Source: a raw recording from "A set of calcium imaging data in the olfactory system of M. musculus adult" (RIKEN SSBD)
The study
Two-photon GCaMP imaging in living mice of sensory neurons, their axon terminals in olfactory bulb glomeruli, and mitral/tufted cells, comparing activity during nasal airflow (natural breathing, artificial sniffing or continuous flow) and during odors at several dilutions.

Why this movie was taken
It is one of many trials, apparently from an odor series; it was not chosen for what it shows and may be uneventful. The mouse is tracheotomized, with artificial sniffing at one cycle per 0.6 s (inferred). GCaMP3 reports calcium in mitral/tufted cells (dendrites in glomeruli, inferred). Odor: acetophenone 1:100 (inferred from the file label), for 12 s. Stimulus times are not recorded; onset near 55 s is inferred from other sampled trials, so the end would be near 67 s. Both panels show the same 509 x 24 µm strip, 0.66 µm per pixel. Top: fluorescence, fixed contrast, lightly smoothed. Bottom: dF/F against the 48-53 s mean, blurred 4 µm: black no change, red +30%, yellow +80%, white +150% or more, blue -25%, cyan -50%. There are 264 frames, 0.106 s apart, each the mean of 3 scans, from 48.0 to 75.9 s of an 81 s recording. No motion or bleaching correction; detector offset not subtracted.

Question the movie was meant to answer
Does fluorescence change around the odor period, where along the strip, in which direction, and is any change related to the sniff cycle?

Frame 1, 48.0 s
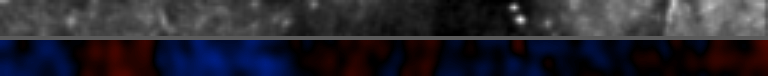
The mouse's olfactory bulb is working before the odor, with mitral/tufted cells fluctuating modestly and unevenly. Sensory neurons sharing one odorant receptor send axons to the same few glomeruli, where they release glutamate onto mitral/tufted dendrites. Local interneurons inhibit this input and the output cells, so an odor can excite some glomeruli and suppress others. GCaMP3 reports the resulting dendritic calcium, a slow, indirect readout of firing and synaptic drive.

Tracheotomy separates nasal airflow from breathing, and an artificial sniff probably draws air through the nose every 0.6 s. In other work, airflow alone drives some sensory neurons mechanically, so these cells may be sniff-paced even in clean air. Acetophenone, expected near 55 s, will test whether odor adds to, suppresses or retimes that activity.

Broad stretches of textured, GCaMP3-positive neuropil, probably glomerular dendrites, flank a dimmer zone with few labelled processes; compact bright spots at its edge could be somata or dendrites in cross-section. Neighbouring stretches tens of micrometres wide sit slightly above or below their baseline mean, by well under 30%. This patchiness fits glomeruli at different sniff phases or spontaneous activity, but one frame within the baseline window cannot separate these from noise or slight tissue movement.

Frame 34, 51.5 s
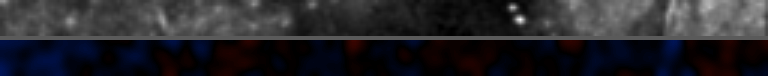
The mitral/tufted network is already paced at the sniff rate before any odor, without any sustained rise or fall. From 48.0 to 51.5 s, dendritic GCaMP3 rises and falls about every 0.6 s, by roughly ±5% in two stretches of neuropil on the same side of the dim zone and only about ±2% in the 50 µm stretch between them and in the neuropil beyond the dim zone. The dim zone barely cycles. In other mice, nasal airflow helps drive basal glomerular activity, and unevenly between glomeruli (PMC13116878), so each sniff probably stimulates mechanosensitive sensory neurons whose receptor type sets how strongly a glomerulus follows. The sniffs are not recorded, so this link rests on the matching period; traces of odor in the air could add to it.

The 50 µm stretch also drifts as a unit, from about 5–10% above baseline near 49 s to 5–7% below it near 51 s, while its neighbors keep cycling around baseline. That fits a single glomerulus whose dendrites share input and coupling, with slow spontaneous activity of its own. Neighboring stretches sometimes show opposite signs partly because they follow the sniff with different strength and slightly different timing. The compact bright spots barely move, so tissue displacement is unlikely.

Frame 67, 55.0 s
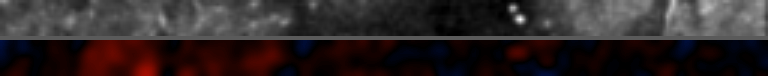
The mitral/tufted dendrites stay sniff-paced up to the expected arrival of acetophenone, and one glomerulus then begins to leave the rhythm. The neuropil on either side of the 50 µm stretch keeps cycling every 0.6 s by about ±4–5%, with peaks near 54.4 and 54.9 s. The faint rise along most of the strip at 54.4 s is mainly one of these scheduled pulses; a few percent in the usually quiet dim zone suggests some shared or out-of-focus signal as well.

At 54.9–55.0 s the 50 µm stretch reaches about 10% above baseline, higher than its recent peaks of about 4%, and does not fall back with its neighbors, which reach about 5% on their usual cycle. Its sensory axons may be starting to release extra glutamate, perhaps because a first trace of odor has arrived. A stronger sniff or a spontaneous burst could still explain it, since the same stretch touched 10% near 49.1 s; persistence over several sniffs would favor odor. Compact bright spots hold position, arguing against large tissue movement.

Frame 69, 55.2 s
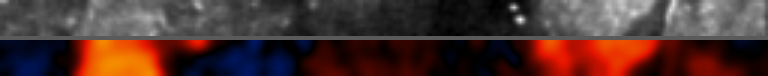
Mitral/tufted dendrites in two separate stretches of neuropil, about 300 µm apart on opposite sides of the dim zone, are now strongly activated. The stretch that rose first stood near 14% at 55.1 s, then jumped to about 50% by 55.2 s. The one beyond the dim zone, about 75 µm wide and only about 3% up at 55.1 s, reached about 30% on average and 40% in places in the same step.

Such steep, near-simultaneous rises suggest a shared trigger. They begin as the 0.6 s airflow cycle turns from trough to upstroke, so this is probably the first inhalation carrying acetophenone to sensory neurons feeding both glomeruli, with synchronized glutamate release driving dendritic calcium. Sharp borders fit glomerular limits: the second response ends at a dark gap, and the neuropil past it rises only by about 10%.

The neuropil between the first stretch and the dim zone is about 5% below baseline, no lower than the troughs of its own earlier sniff cycle, so this is not yet inhibition. Stable bright spots argue against movement.

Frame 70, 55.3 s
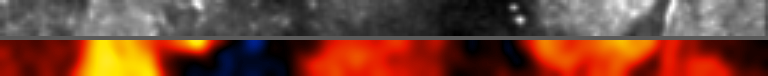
Acetophenone's probable effect is spreading to more glomeruli, with mitral/tufted dendrites joining at different times within a single sniff cycle. The dim zone's half nearer the first responder, about 85 µm wide, jumps from about 6% to 20–40% above baseline, about one frame behind the early stretches, and the neuropil on the first responder's other side turns up in the same frame. The neuropil past the dark gap climbs to about 20–30% at its inner side, so the border I noted there separates a faster response from a slower one, not a responder from a non-responder.

Staggered onsets fit sensory inputs with different odor sensitivity, or local inhibition delaying some glomeruli, though GCaMP3's slow rise blurs the true timing. The early stretches keep climbing, to about 75% and 40%, as calcium accumulates. A small patch beside the first also rises sharply, perhaps a separate dendritic process.

Neuropil between the first stretch and the newly active zone stays slightly below baseline although its own airflow pulse should be starting, and the darkest part of the dim zone rises only a few percent. The spread is therefore selective, and scattered light or a focus shift is unlikely to explain it.

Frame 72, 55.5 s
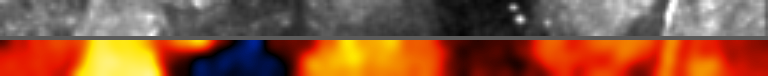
Acetophenone's probable effect is now separating glomeruli by time course, with some mitral/tufted dendrites peaking while others are still being recruited. The first responder keeps gaining calcium, to roughly 100% above baseline, and the active half of the dim zone climbs to about 60%. The early responder just beyond the dim zone has instead stopped rising, near 40%. Its sensory drive may be fading after the inhalation, or local inhibition may be curbing it.

The neuropil at the far end, past the dark gap, is only slightly raised at 55.4 s, then reaches roughly 20–25% by 55.5 s across at least 25 µm. My earlier single slower responder there therefore contains at least two domains, perhaps separate glomeruli.

Between the two strongest responders, about 55 µm of neuropil sits roughly 5–10% below baseline. Its airflow pulse, which lifted it about 5% above baseline one sniff earlier, is due at this moment but is almost absent. Passive decay of earlier calcium would not remove a new pulse, so interneurons recruited by the responding glomeruli are probably inhibiting it; weaker sensory drive in the presence of odor could do the same.

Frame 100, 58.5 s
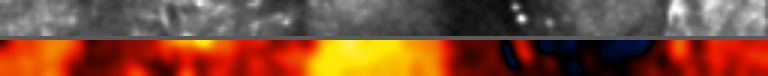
Acetophenone drives most glomeruli in a pulse every 0.6 s, while the response is being redistributed between them. In the dim zone's active half, mitral/tufted dendrites swing between about 50% and 80% above baseline for five successive cycles, and the neuropil on the first responder's other side between about 25% and 45%, fitting a burst of glutamate release at each inhalation.

The first responder peaks near 110% at 55.8–56.0 s, then answers each sniff with less: about 95%, 70%, 40% and 25%, reaching 17% by 58.5 s. The early responder beyond the dim zone fades to baseline by about 57.5 s. Sensory adaptation or growing inhibition could explain both; the dim zone's steady pulses show that this loss is glomerulus-specific. The far neuropil peaks near 60% at 56.3 s and follows each sniff 0.1–0.2 s after the dim zone.

The intervening neuropil dips to about −12% at 55.7 s, then climbs sniff by sniff, with peaks near 0, 5, 10, 18 and 27%. Its recovery starts while the first responder is still near maximum but parallels that glomerulus's decline, so release from lateral inhibition may contribute, as may slowly growing excitation. Paired rises and falls beside the compact spots reveal about 1 µm of movement, so fine texture is unreliable.

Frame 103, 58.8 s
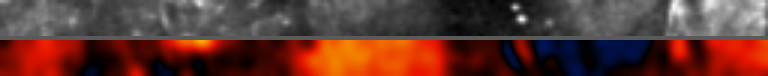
The glomeruli are losing calcium together in another trough of the sniff-paced rhythm, as sensory drive pauses between inhalations while acetophenone should still be present. Over 0.3 s, mitral/tufted dendrites in the dim zone's active half fall from about 75% to 45% above baseline, the intervening neuropil from about 27% to 7%, and the neuropil on the first responder's other side from about 45% to 23%. This pace fits calcium clearance and slow GCaMP3 decay with little new input. The intervening neuropil's drop is therefore a pause between pulses, not the end of its late recruitment, and says little about whether lateral inhibition has lifted.

The first responder slips from 17% to about 8%, continuing its sniff-by-sniff loss. The early responder beyond the dim zone sits just below baseline, by about 3%, too little to claim inhibition. The far neuropil first rises to nearly 40% and only then falls, as expected if it follows each inhalation 0.1–0.2 s later than the rest. The darkest zone is steady, making a uniform focus shift unlikely.

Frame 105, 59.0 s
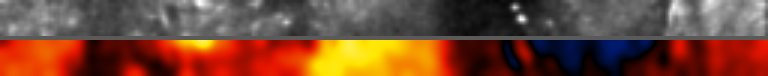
The next inhalation is probably driving the glomeruli again, one 0.6 s cycle after the last upstroke. Within 0.2 s, mitral/tufted dendrites in the dim zone's active half rise from about 45% to 70% above baseline, the intervening neuropil from 7% to 27%, and the neuropil on the first responder's other side from about 23% to 40%; the small patch beside the first responder brightens sharply too. A renewed burst of glutamate from sensory axons would do this in several glomeruli at once. The upstroke keeps the phase of the cycles seen since odor arrived, about six periods after the first response.

The intervening neuropil, silent during the first odor sniff, now takes part fully, so inhibition may have lifted from it or its own excitation may have grown.

The first responder stays near 10% with almost no pulse, so most of its response is lost. The early responder beyond the dim zone stays near baseline, and the far neuropil slips from about 30% to 22% because its lagged cycle is still in its trough. The renewed drive is selective, not a strip-wide focus change.

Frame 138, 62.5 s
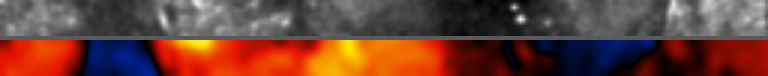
The glomerulus that responded first is now suppressed while acetophenone is probably still present and its neighbors keep pulsing with each sniff. Its mitral/tufted dendrites drop from about 11% above baseline at 59.0 s to near it at 59.7 s, then settle roughly 10% below it by 60.7–62.5 s, with almost no sniff modulation. The change fills the same 50 µm domain, while neuropil on both sides stays about 20–45% up, so bleaching or a strip-wide focus change cannot explain it.

Falling below baseline suggests loss of airflow-driven or spontaneous activity as well as the odor response. Adapted sensory neurons could do this; after a 30 s odor in anesthetized mice, lasting loss of glomerular responses was traced to the periphery (PMC4585128). Inhibition of axon terminals or dendrites could do the same.

The intervening neuropil strengthens, its sniff peaks growing from about 28% to 40–45%, consistent with waning lateral inhibition or growing excitation. Every 0.6 s the dim zone's active half swings between about 45% and 65–70%, with only a slight decline, and the far neuropil keeps its lagged pulses of 30–35%. The early responder beyond the dim zone stays a few percent below baseline without a clear pulse.

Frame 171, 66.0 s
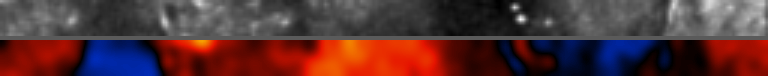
The bulb's response to acetophenone holds at a sniff-paced plateau, declining only slowly before the odor's expected end near 67 s. In the dim zone's active half, mitral/tufted dendrites pulse every 0.6 s, with peaks slipping from about 66% to 61% above baseline. The intervening neuropil keeps swinging between about 20% and 40–45%, slightly less toward the end. Mild sensory adaptation or growing inhibition could produce this small decline; at 66.0 s these domains are simply in a trough between inhalations, at about 38% and 15%.

The first responder sinks slightly, to about −10 to −14%. Its continued silence shows that release from lateral inhibition alone cannot sustain its neighbor, which still needs excitatory drive. The early responder beyond the dim zone stays about 5% below baseline, while the far neuropil's lagged pulses weaken slowly, their mean falling from about 25% to 20%.

Near 63 s the compact spots shift by about 1 µm. The intervening neuropil's dip then is an ordinary sniff trough, and the suppressed domains and the dim zone's response persist, supporting real calcium differences there.

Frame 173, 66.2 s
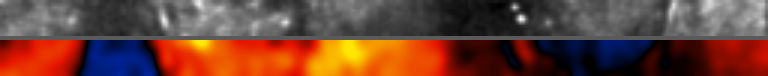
Acetophenone-responsive glomeruli are still being strongly driven by each inhalation. Mitral/tufted dendrites in the intervening neuropil jump from about 15% to 33% above baseline within 0.1 s, then reach about 42%. The dim zone's active half climbs from about 38% to 56%, and the neuropil on the other side of the first responder from about 17% to 32%.

Such a fast, shared upstroke fits a new inhalation triggering synchronized glutamate release. It comes about 18 sniff periods after the first response, in an unbroken series of 0.6 s cycles, so sniff-pacing is well supported even though the sniffs themselves are not recorded.

The first responder stays 10–15% below baseline and the early responder beyond the dim zone about 5% below, so this inhalation does not visibly re-excite them. The far neuropil first dips, then starts to rise, as its lagged cycle predicts. The compact spots hold still, arguing against movement.

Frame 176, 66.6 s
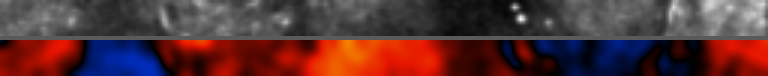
The glomeruli have nearly completed another activity cycle, with calcium falling again as sensory drive probably pauses between inhalations. Mitral/tufted dendrites in the intervening neuropil drop from about 42% to 15% above baseline, and the dim zone's active half from about 58% to 37%, both returning to their 66.0 s levels after about 0.6 s. The rise takes about 0.2 s and the fall about 0.3 s; the slower fall probably reflects calcium clearance and GCaMP3 kinetics. Because acetophenone is expected to stop near 67 s, odor ending could contribute to this fall; another upstroke would argue against that.

The far neuropil instead rises from about 20% to 28% by 66.4 s and only then eases, keeping its lag of 0.1–0.2 s behind the other glomeruli. The first responder stays suppressed, and steady compact spots argue against movement.

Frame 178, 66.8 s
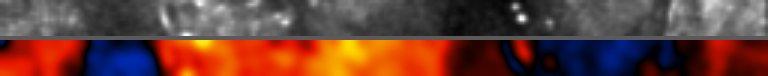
A new inhalation is probably driving the glomeruli again, so the fall at 66.6 s was a trough between sniffs, not the end of the acetophenone response. Mitral/tufted dendrites in the intervening neuropil climb from about 15% to 40% above baseline within 0.2 s, and the neuropil on the first responder's other side rises to nearly 30%. The dim zone's active half gains little at 66.7 s, then reaches about 52%, so it trails slightly; over many cycles this delay averages only a few hundredths of a second.

This upstroke follows the last by about 0.6 s, continuing the series unbroken. Its undiminished size suggests odor still reaches the receptors, though lingering odor in the mucus could do the same.

The far neuropil drops from about 23% to 12% as the others rise, which fits its lagged sniff phase. The first responder and the early responder beyond the dim zone stay suppressed, so sniff-paced drive still does not visibly recruit them.

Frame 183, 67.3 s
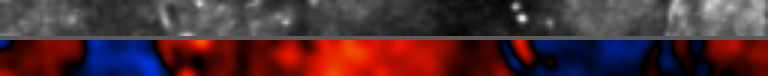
The glomeruli are probably running down after another inhalation, and this fall goes slightly deeper than the last. Calcium in mitral/tufted dendrites peaks at 66.9 s, then drops: the intervening neuropil goes from about 40–50% to 5–10% above baseline by 67.3 s, and the dim zone's active half from 60–75% to 30–40%. The smooth decline fits a pause in glutamate release followed by calcium clearance and slow GCaMP3 decay.

Counting 0.6 s from the last upstroke, the next should begin around 67.3 s, but these domains are still falling. Acetophenone may be ending, as expected near 67 s, although slight sniff jitter would look the same. A missing or smaller next pulse would favor odor offset.

The far neuropil climbs from about 10–15% to 30% by 67.1 s, then eases back, peaking 0.1–0.2 s after the others, which supports its lagged sniff phase. The first responder and the early responder beyond the dim zone stay suppressed, so neither shows a visible off-response yet.

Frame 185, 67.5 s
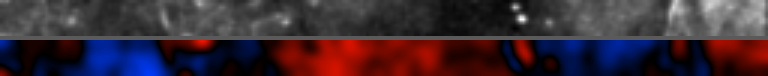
Acetophenone's excitatory drive is probably ending, because the expected sniff pulse does not arrive and the glomeruli keep losing calcium. After upstrokes near 66.2 and 66.8 s, the next was due around 67.3–67.4 s. Instead, mitral/tufted dendrites in the dim zone's active half decline from about 30–40% to 20–25% above baseline. The intervening neuropil slips from 5–10% above baseline to slightly below it, under its earlier sniff troughs, and the neuropil on the first responder's other side falls to about baseline. The gradual decline fits calcium clearance without a new burst of glutamate release.

This favors odor offset near the expected 67 s, although a delayed or skipped sniff would look the same for now. The dip below baseline could reflect lingering inhibition or adaptation weakening airflow drive, but is too small to separate these.

The far neuropil holds near 15–20%, so the loss is not strip-wide. The first responder and the early responder beyond the dim zone stay suppressed, with no rebound yet.

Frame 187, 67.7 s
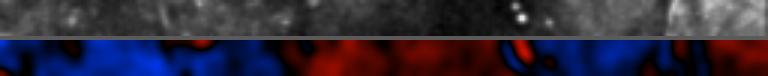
The glomeruli keep running down with no new pulse, which strengthens the case that acetophenone's drive has ended. The next sniff-paced upstroke is now 0.3–0.4 s overdue, more than slight jitter should produce, although a pause in the artificial sniffing would look the same. In the dim zone's active half, dendritic calcium in mitral/tufted cells falls steadily from about 20–25% to 10–15% above baseline, a smooth decay that fits calcium clearance and slow GCaMP3 kinetics.

The intervening neuropil sinks further, to about −10%, and the neuropil on the first responder's other side also dips below baseline. The first responder, still about −10 to −15%, no longer stands out sharply from these neighbors. Their continued fall makes a real loss of baseline activity more plausible: adapted sensory neurons may answer clean airflow weakly, or inhibition may linger, with uncorrected bleaching perhaps adding a little. The far neuropil eases only slightly, and the early responder beyond the dim zone stays suppressed.

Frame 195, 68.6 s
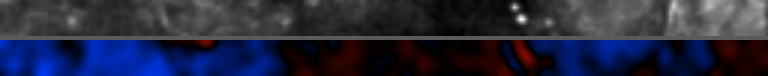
Most of the glomeruli are settling toward their clean-air state after the probable end of acetophenone, and one of them already answers a sniff. Mitral/tufted dendrites in the intervening neuropil rise from about −9% at 67.8 s to just above baseline at 68.1 s, then sink back by 68.6 s. This bump comes when the next pulse on the 0.6 s schedule is due and is about as large as this domain's pulses before odor, so it is probably airflow drive from continued sniffing. That favors loss of odor over a pause in the artificial sniff, though residual odor or a spontaneous event cannot be excluded from one bump.

The neuropil on the first responder's other side followed airflow just as strongly before odor, yet shows no pulse now and drifts to about −14%. Its sensory neurons may be adapted, or inhibition may linger; bleaching alone would dim it without removing the pulse.

The dim zone's active half decays to within a few percent of baseline. The far neuropil nearly reaches baseline during the bump and recovers slightly afterward, weakly supporting its lag. The first responder stays near −16% and the early responder beyond the dim zone near −8%, both without a pulse.

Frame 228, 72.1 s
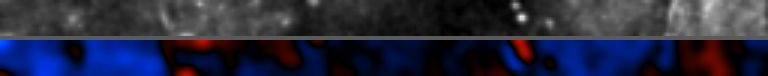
The bulb is recovering unevenly after the probable end of acetophenone: one stretch regains its airflow rhythm while others stay low and unresponsive. The intervening neuropil climbs from about −9% at 68.6 s to near baseline and again pulses on a 0.6 s schedule, with peaks of 5–9% at 70.0, 71.2 and 71.8 s, close to its size before odor. One due pulse near 70.6 s is almost missing, so the drive is still irregular. Sniffing has therefore continued in probably clean air.

The first responder's mitral/tufted dendrites remain about 16–17% below baseline and the neuropil on its other side about 12–16% below, roughly 5 s after the expected offset. The first responder's airflow rhythm is gone and its companion's is only weakly returning. Persistent sensory adaptation, which would also weaken airflow drive, or long-lasting inhibition could explain this; bleaching would lower the signal without abolishing the rhythm.

The dim zone's active half has finished decaying to baseline, and the early responder beyond it stays about 9% low, also without its earlier rhythm. A narrow patch in the far neuropil stands 5–15% up and pulses weakly, later in the cycle than the intervening neuropil; slight tissue shift across its bright texture could contribute to its steady level.

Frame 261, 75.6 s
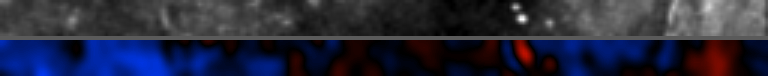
Eight to nine seconds after acetophenone's probable end, the bulb is partly back to its sniff-paced state. The neuropil on the first responder's other side stays 7–15% below baseline, but its 0.6 s rhythm has returned to about half its size before odor and its mean creeps upward. Sensory neurons recovering from adaptation, or inhibition wearing off, would both restore responses to airflow in this way.

The first responder's mitral/tufted dendrites stay about 17% below baseline with no visible rhythm and no rebound, so its deficit outlasts its neighbor's. The intervening neuropil, near baseline at 72.4–72.9 s, slips to about −10% at 73.2–73.9 s, then cycles weakly around −5%, so its recovery was not stable; spontaneous or slow inhibitory fluctuation could cause that. The dim zone's formerly active half stays at baseline, and the far neuropil's outer edge is close to it, which argues against uniform bleaching. The early responder beyond the dim zone stays about 8% low.

The narrow far patch persists, averaging about 19% at 74.9 s and nearly 30% at its brightest, with a weak 0.6 s rhythm. Calcium probably contributes, but steady paired rises and falls beside the compact spots suggest a lasting tissue shift of about 1 µm.

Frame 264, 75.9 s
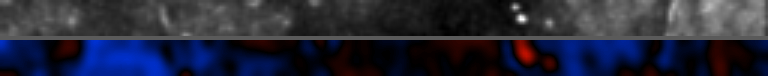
The glomeruli end the movie with a sniff-paced fluctuation in probably clean air. Between 75.6 and 75.9 s, mitral/tufted dendrites on the first responder's other side climb from about −13% to −4%. This continues the 0.6 s cycle that has been re-emerging there for the past few seconds and reaches a higher peak than before, so sensory axons probably respond to airflow again. The intervening neuropil dips to about −10% at 75.7 s and returns to about −4%, a weaker, slightly later pulse.

The narrow far patch falls from about 13% to 5% as the others rise, keeping its later phase in the cycle. The compact spots' paired signals stay steady meanwhile, so tissue shift alone cannot explain that patch.

The first responder stays 16–17% low and flat even as its neighbors pulse. That fits lasting, glomerulus-specific adaptation or inhibition, since bleaching would not remove its airflow rhythm; the movie ends before it recovers.

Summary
Each olfactory glomerulus pools sensory axons carrying one receptor type, and local interneurons shape the drive reaching its mitral/tufted dendrites. Before odor (48–55 s), dendritic GCaMP3 already cycled every 0.6 s, by about ±5% in two stretches of neuropil and ±2–2.5% in two others, probably driven by sniffed air. At 55.2 s two domains about 300 µm apart rose steeply, and others joined within 0.3 s, probably as an inhalation delivered acetophenone. By 55.5 s the first responder stood about 100% above baseline, while its neighbor sat 5–10% below and missed its airflow pulse.

The pattern then reorganized. The first responder answered each sniff less, passed baseline near 59.7 s and settled about 10% below it. Its neighbor climbed sniff by sniff to pulses of 40–45%, and the dim zone's active half pulsed between about 40% and 80% with slow decline. Every responsive domain that stayed active pulsed at 0.6 s until about 67 s. The pulse due near 67.3 s failed and calcium decayed, probably at odor offset. Small airflow-like pulses then returned in some domains, but the first responder stayed 16–17% low and without rhythm.

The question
The movie answers it well for change, place and direction. Fluorescence changes around the inferred odor period: increases occupy several domains, decreases are local, and the same domain can reverse sign. The darkest part of the dim zone changes by only about 10%. Loss of excitation is clear from 67.5 s.

Sniff relation is strongly supported. The same 0.6 s period runs before, during and after odor, and odor raises its swing to about ±10–12% in the most responsive domains. Three companion trials show the same rhythm and order of recruitment; in the two where airflow cycles arrive earlier relative to the recording, odor responses also start earlier. Odor also seems to shift timing slightly in all four trials: the intervening neuropil peaks 0.04–0.07 s earlier than in air and the neuropil on the first responder's other side 0.02–0.05 s later, though pulse shape and GCaMP3 kinetics could contribute. Sniffs and odor timing were not recorded, and no trial without odor was compared.

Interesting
1. The first responder switches from strongest excitation to suppression lasting beyond 75 s and loses its airflow rhythm. All four trials show this, and each trial starts with this glomerulus bright again, so permanent bleaching is an unlikely cause. Sensory adaptation, presynaptic inhibition or postsynaptic inhibition could each do it; adaptation has precedent, since habituation after a 30 s odor was traced to the periphery (PMC4585128). Confidence is high in the switch, not the cause. Imaging axon terminals and dendrites together, with GABA receptor blockers and no-odor trials, would separate these.

2. The intervening neuropil is held below baseline at odor onset, then recruited over about 3 s as the first responder fades, in all four trials. Release from lateral inhibition is possible, but its recovery begins while the first responder is still near peak, and strong lateral inhibition between glomeruli is sparse in other work (PMC6367436). Confidence is low to moderate, since slowly growing excitation fits too. Silencing the first glomerulus, or blocking inhibition locally, should advance its neighbor's response if inhibition delays it.

3. The far neuropil starts last and follows each odor sniff about 0.14 s after the dim zone, in all four trials. Lower odor sensitivity, slower odor access, inhibitory delay or cell type could set this phase; elsewhere mitral/tufted latencies vary more than sensory input explains (PMC6597857). Confidence in the lag is high, in its cause low. Recording sniff pressure and varying concentration and sniff rate would test it.

